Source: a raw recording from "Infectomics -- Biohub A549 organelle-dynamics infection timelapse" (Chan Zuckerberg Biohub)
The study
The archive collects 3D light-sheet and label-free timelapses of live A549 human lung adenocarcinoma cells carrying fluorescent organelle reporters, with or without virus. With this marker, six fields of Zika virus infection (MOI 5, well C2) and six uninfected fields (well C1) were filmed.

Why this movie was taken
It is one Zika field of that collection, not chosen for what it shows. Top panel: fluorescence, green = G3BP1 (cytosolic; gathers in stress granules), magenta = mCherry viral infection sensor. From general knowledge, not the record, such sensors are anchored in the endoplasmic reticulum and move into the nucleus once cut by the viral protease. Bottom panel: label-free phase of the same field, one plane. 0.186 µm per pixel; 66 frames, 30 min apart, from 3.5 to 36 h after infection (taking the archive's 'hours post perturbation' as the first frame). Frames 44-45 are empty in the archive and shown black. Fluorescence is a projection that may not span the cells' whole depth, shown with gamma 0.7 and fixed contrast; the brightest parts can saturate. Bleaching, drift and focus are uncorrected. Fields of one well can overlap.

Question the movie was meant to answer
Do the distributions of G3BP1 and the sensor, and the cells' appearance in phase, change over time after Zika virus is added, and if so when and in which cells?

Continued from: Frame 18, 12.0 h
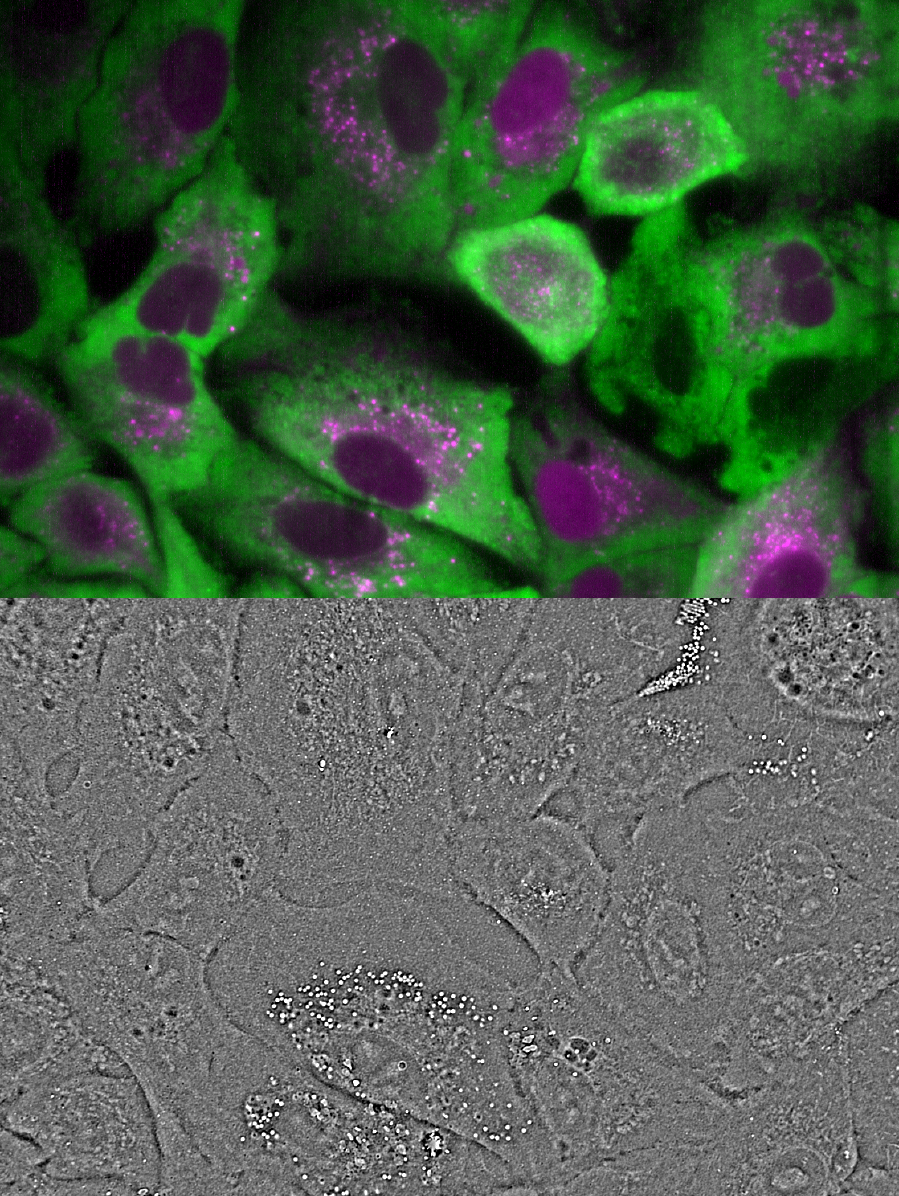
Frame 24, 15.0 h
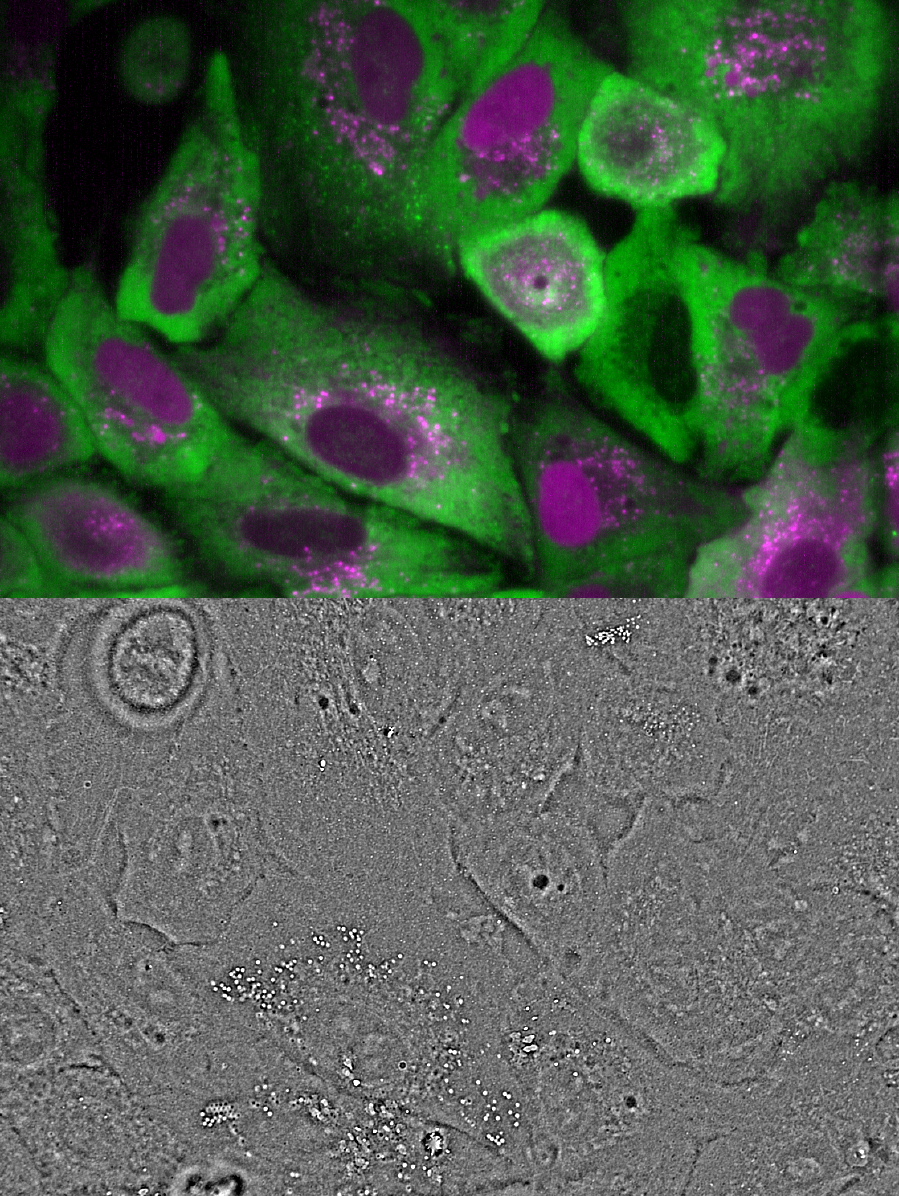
A second stress response begins, this time in the large spread cell: its G3BP1 is smooth at 14.5 h and holds about 40 small foci by 15.0 h. Such rapid condensation fits stress-granule assembly. Unlike the first granule-forming cell, this one has an intact nucleus whose sensor signal has been creeping up, so sensed viral RNA is a plausible trigger.

One upper cell beside it rounds up, most likely entering mitosis. It still has a broad body at 14.0 h, narrows to a spindle with a long tail by 14.5 h, and is a smooth sphere about 15 µm across by 15.0 h. Detachment before death is possible, but the cell shows no blebbing or fragments. Its dim G3BP1 may reflect height outside the projection.

The first daughter pair separates, and their lobed nuclei smooth into ovals, supporting incomplete nuclear reshaping after division. A round G3BP1-free void appears in the lower compact cell by 14.5 h and persists, matching a phase-dark body; it is probably a vacuole or large droplet.

Nuclear sensor is now clearly rising in many cells. The cell below the sensor-poor daughters has roughly 2.7 times its early level, and the first pair's upper daughter, the lobed-nucleus cell and the spread cell each gain by half or more since 12.0 h. The granule-rich and upper compact nuclei do not change, which favours protease activity over a field-wide drift.

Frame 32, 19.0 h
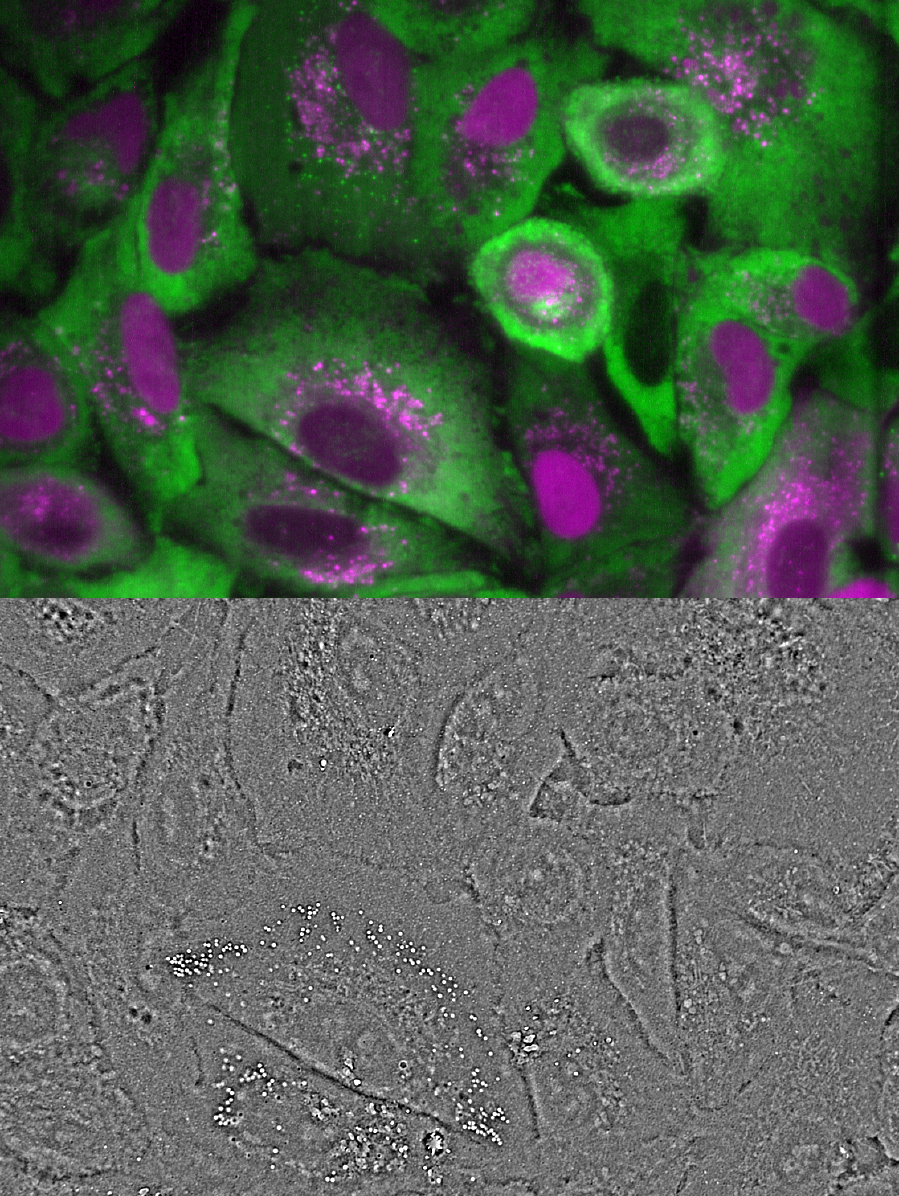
The upper cell that rounded has divided. By 15.5 h phase shows a tapered body joined by a narrow bridge to a second body at the field edge, as in late division, and from 16.5 h the daughter in view is flat with a clear nucleus that gradually gains sensor.

The lower compact cell is now a strong candidate for infection. Its G3BP1-free void vanishes between 16.0 and 16.5 h, perhaps by fusion or collapse. Its nuclear sensor rises by more than half between 15.0 and 19.0 h while G3BP1 over the nucleus falls by more than half. Thickness should move both signals together, so protease cutting explains this better, although flattening probably helps to reveal the nucleus. A G3BP1-rich patch lies beside it. Many other nuclei brighten too, but the granule-rich and upper compact ones stay near their starting levels, so infection or reporter state probably differs between cells.

The large spread cell keeps its G3BP1 foci throughout; after a dip to about 20 at 15.5 h there are again about 40 by 18.5–19.0 h. A sustained response contrasts with the earlier 1.5-hour pulse, and suggests that stress in this cell is not resolved.

The lobed nucleus between the sensor-poor daughters smooths into one bean shape, favouring a single deformable nucleus. The daughter beside it narrows as another cell moves in from the side.

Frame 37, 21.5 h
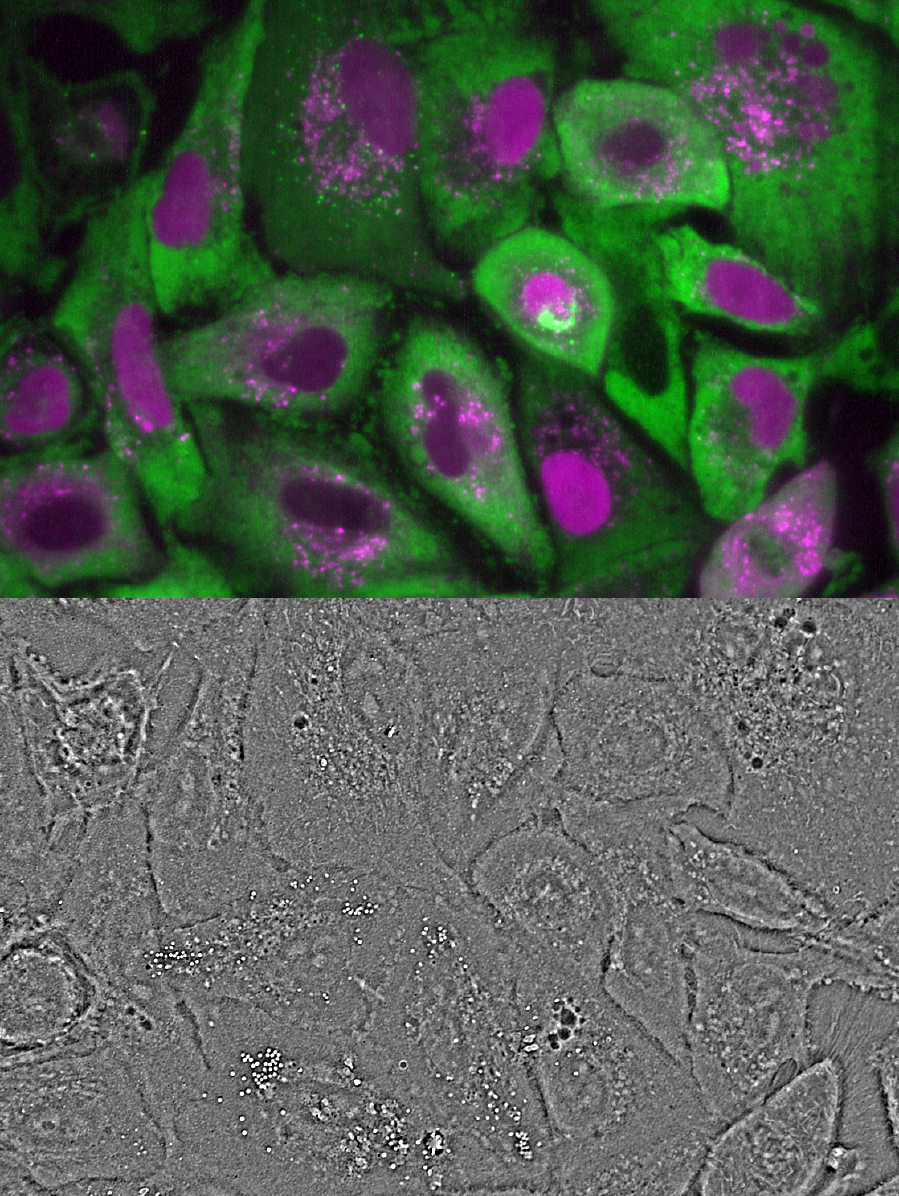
The granule-rich cell in the lower centre has divided. It is flat at 19.5 h, rounded with its nuclear outline gone by 20.0 h, and two daughters by 20.5 h. Both reform nuclei that largely exclude G3BP1, and both inherit refractile granules. Another cell in the lower corner loses its nuclear outline and contracts at 21.5 h, probably entering mitosis.

The lower compact cell keeps its strong nuclear sensor while its G3BP1 patch sharpens into a bright crescent against the nucleus, and about 20 small G3BP1 foci appear around it from 19.5 h. Both changes fit a stress or replication response in an infected cell. In other Zika-infected cells G3BP1 colocalises strongly with double-stranded RNA (PMC6613768), so the crescent could be a replication site, but this is unproven. The large spread cell still holds 40–50 foci.

The daughter that re-spread in the upper corner is failing. From 19.5 h it pulls in its margins, its diffuse G3BP1 fades and leaves a few bright foci, and its nuclear sensor, which had been rising, then falls too. Cell injury with loss of soluble protein is likely.

In the large cell that formed stress granules at 10.5 h, rounded G3BP1-poor bodies become clear and hold uniform, nucleus-like sensor signal, suggesting nuclear lobes or micronuclei; small sensor-free voids nearby are probably vacuoles or droplets.

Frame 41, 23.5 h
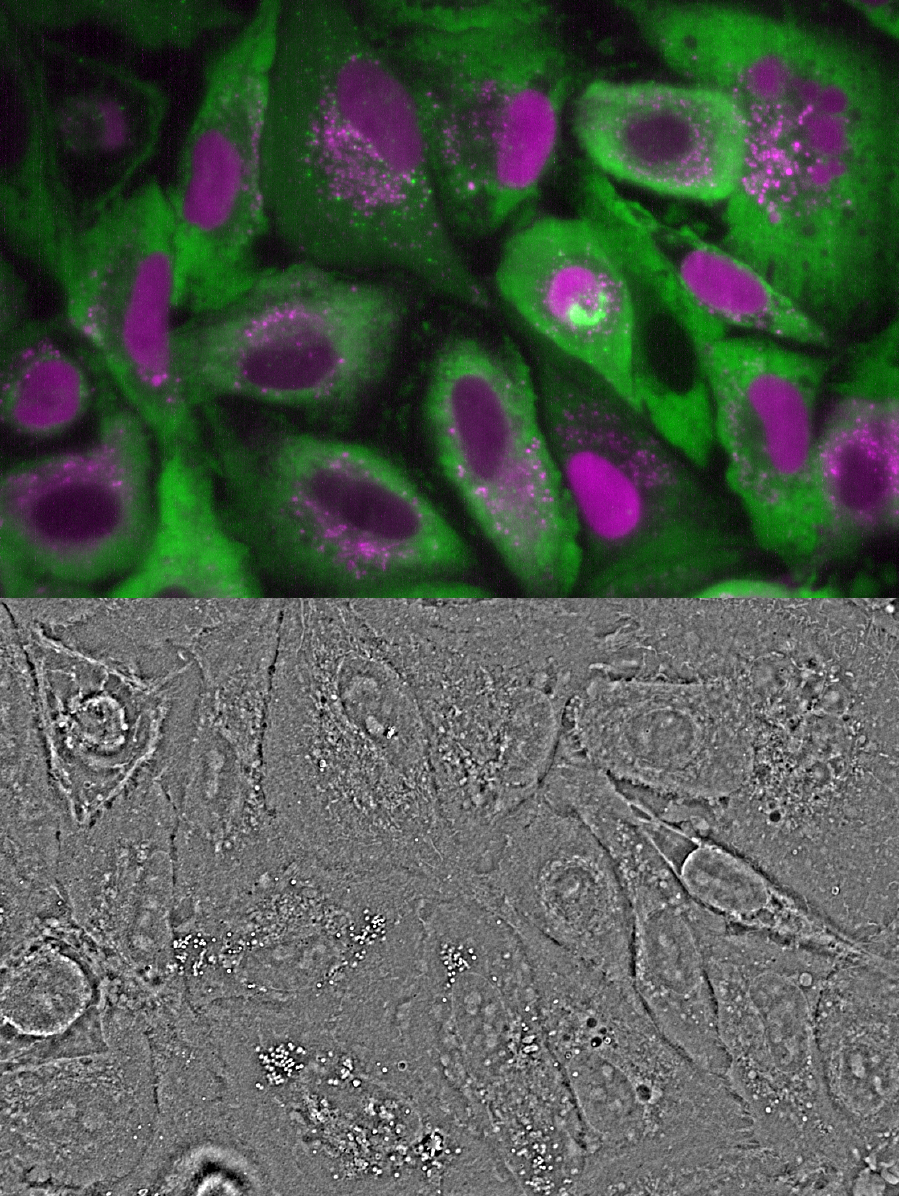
The lower-corner cell has completed mitosis, so cells still divide nearly a day after virus was added. By 22.0 h it forms two bodies, and the daughter remaining in view rebuilds a nucleus with less sensor than its cytoplasm. One granule-rich daughter's constricted nucleus becomes a smooth oval by 22.5 h.

The lower compact cell retains its nuclear sensor and bright G3BP1 crescent as it spreads a tapered process, while the small foci around it become fewer. The crescent is therefore longer-lived than the 10.5 h stress granules, fitting a stable juxtanuclear assembly, possibly a replication site, though aggregation remains possible. The large spread cell still carries 40–50 foci, and a cell at the upper edge shows a burst of bright foci at 23.0 h. Stress granules are thus forming in several cells, some persistently and some briefly.

The elongated cell nearby contracts into a narrow spindle, leaving strands, probably retraction fibres. The upper-corner cell remains attached with a shrunken, refractile centre but very little G3BP1, making injury with loss of cytosolic protein more likely than lifting.

Nuclear sensor in the brightest nucleus, below the sensor-poor cell, has paused at about four times its starting level, so cutting or import may have reached a temporary balance with loss.

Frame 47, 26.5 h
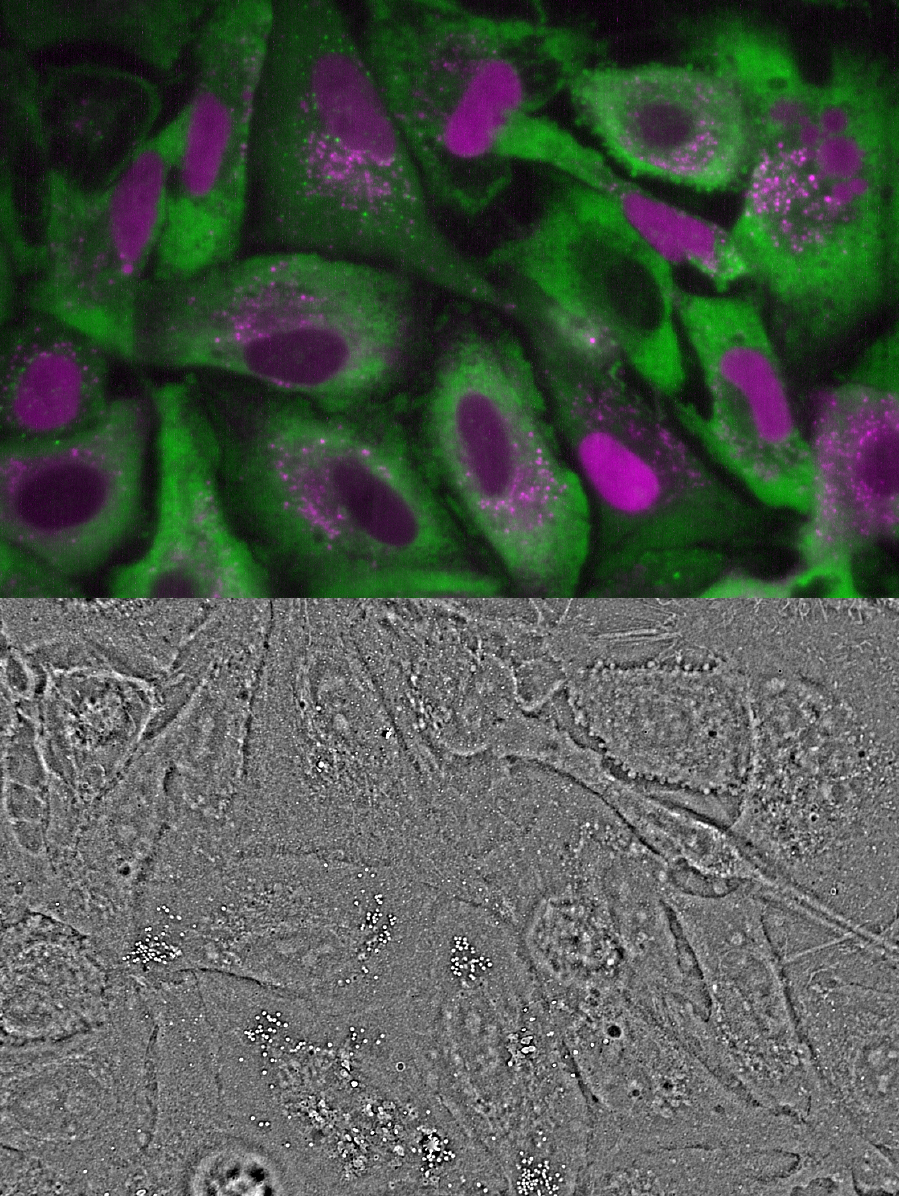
The lower compact cell, one of the field's best infection candidates, has probably died. It withdraws its tapered process and rounds by 24.5 h, with nuclear sensor and the G3BP1 crescent still intact. By 26.0 h it is a shrunken body without a recognisable sensor-filled nucleus or crescent. By 26.5 h almost no fluorescence remains, while phase shows a coarse, granular body about 15 µm across. Losing both proteins suggests membrane rupture and leakage. Lifting out of the imaged depth, perhaps in mitosis, could also dim the cell, but the granular remains favour death. Zika-induced death is plausible but unproven; the crescent may have been a stress- or damage-related aggregate instead of a replication site.

The neighbouring sensor-poor cell broadens into the vacated space. The spindle-shaped cell re-extends a broad process toward the upper cell. The upper-corner cell loses its remaining nuclear sensor, strengthening the case for lethal injury.

Among survivors, the large spread cell keeps about 35 G3BP1 foci, and a sensor-positive cell at the left edge has formed about ten since 24.5 h, so stress granules are sustained in some cells. The brightest nucleus, next to the dead cell, resumes its sensor rise, arguing that cutting continues there.

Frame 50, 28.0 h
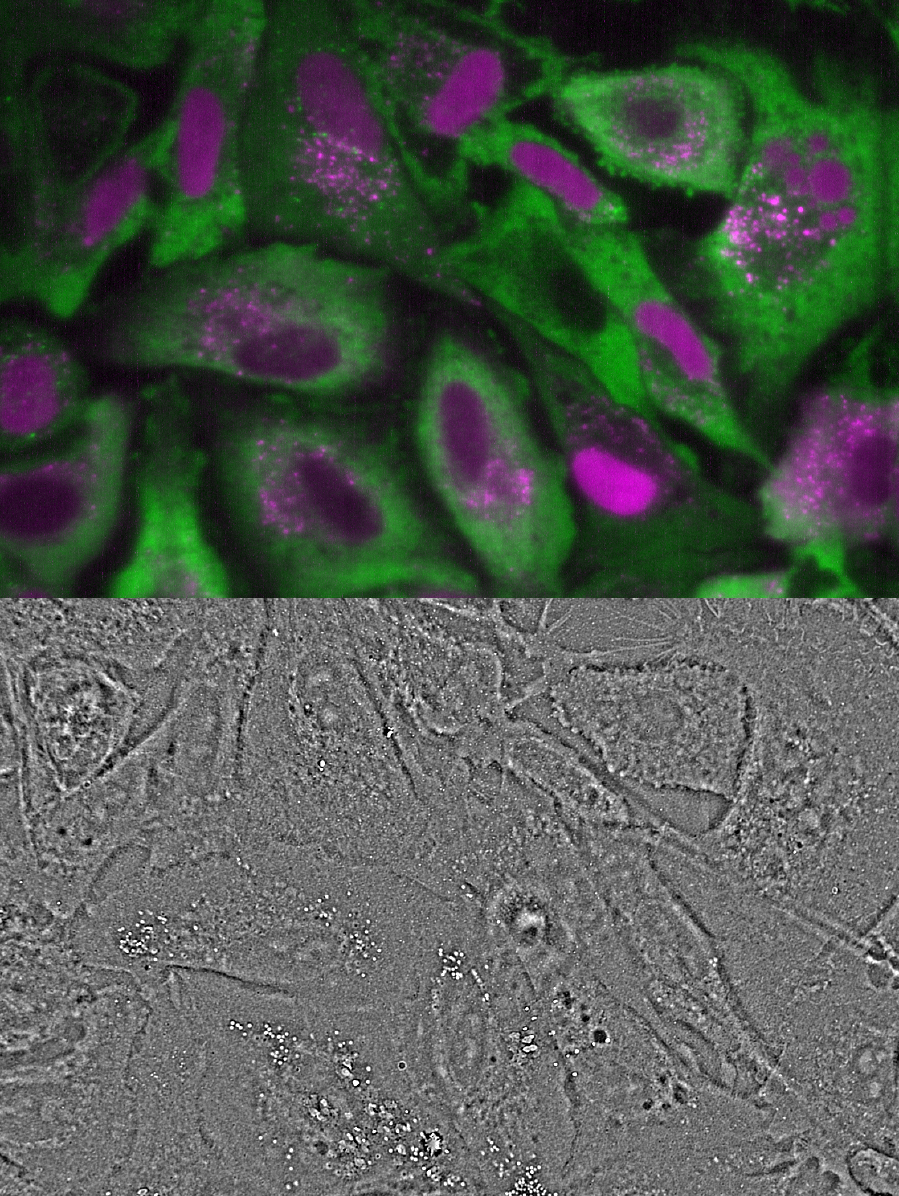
The lower compact cell is now clearly dead rather than dividing. Its granular remains condense by 27.0 h into a small refractile body, the last fluorescence there disappears, and no daughters or refilled cytosol follow by 28.0 h. The body now seems to lie on or beside the sensor-poor cell, which has not visibly engulfed it.

Two living neighbours migrate in the same direction. The spindle-shaped cell pulls in its rear and carries its nucleus roughly 20 µm toward the upper cell, leaving long strands behind, probably retraction fibres. The cell with the bean-shaped nucleus slides alongside the sensor-poor cell and narrows its own rear. Actomyosin contraction of the trailing ends would explain both.

Nuclear sensor diverges further between cells. The cell below the sensor-poor one has the strongest signal and gains about another 20% in these 1.5 hours, while the granule-rich daughters' nuclei stay dim. Protease activity probably differs between cells, though reporter level may too. Its G3BP1 stays diffuse despite the high sensor, whereas the large spread cell keeps 25–35 foci with a much weaker nuclear signal. Nuclear sensor and stress granules therefore need not go together, as expected if infection is sensed or suppressed differently from cell to cell.

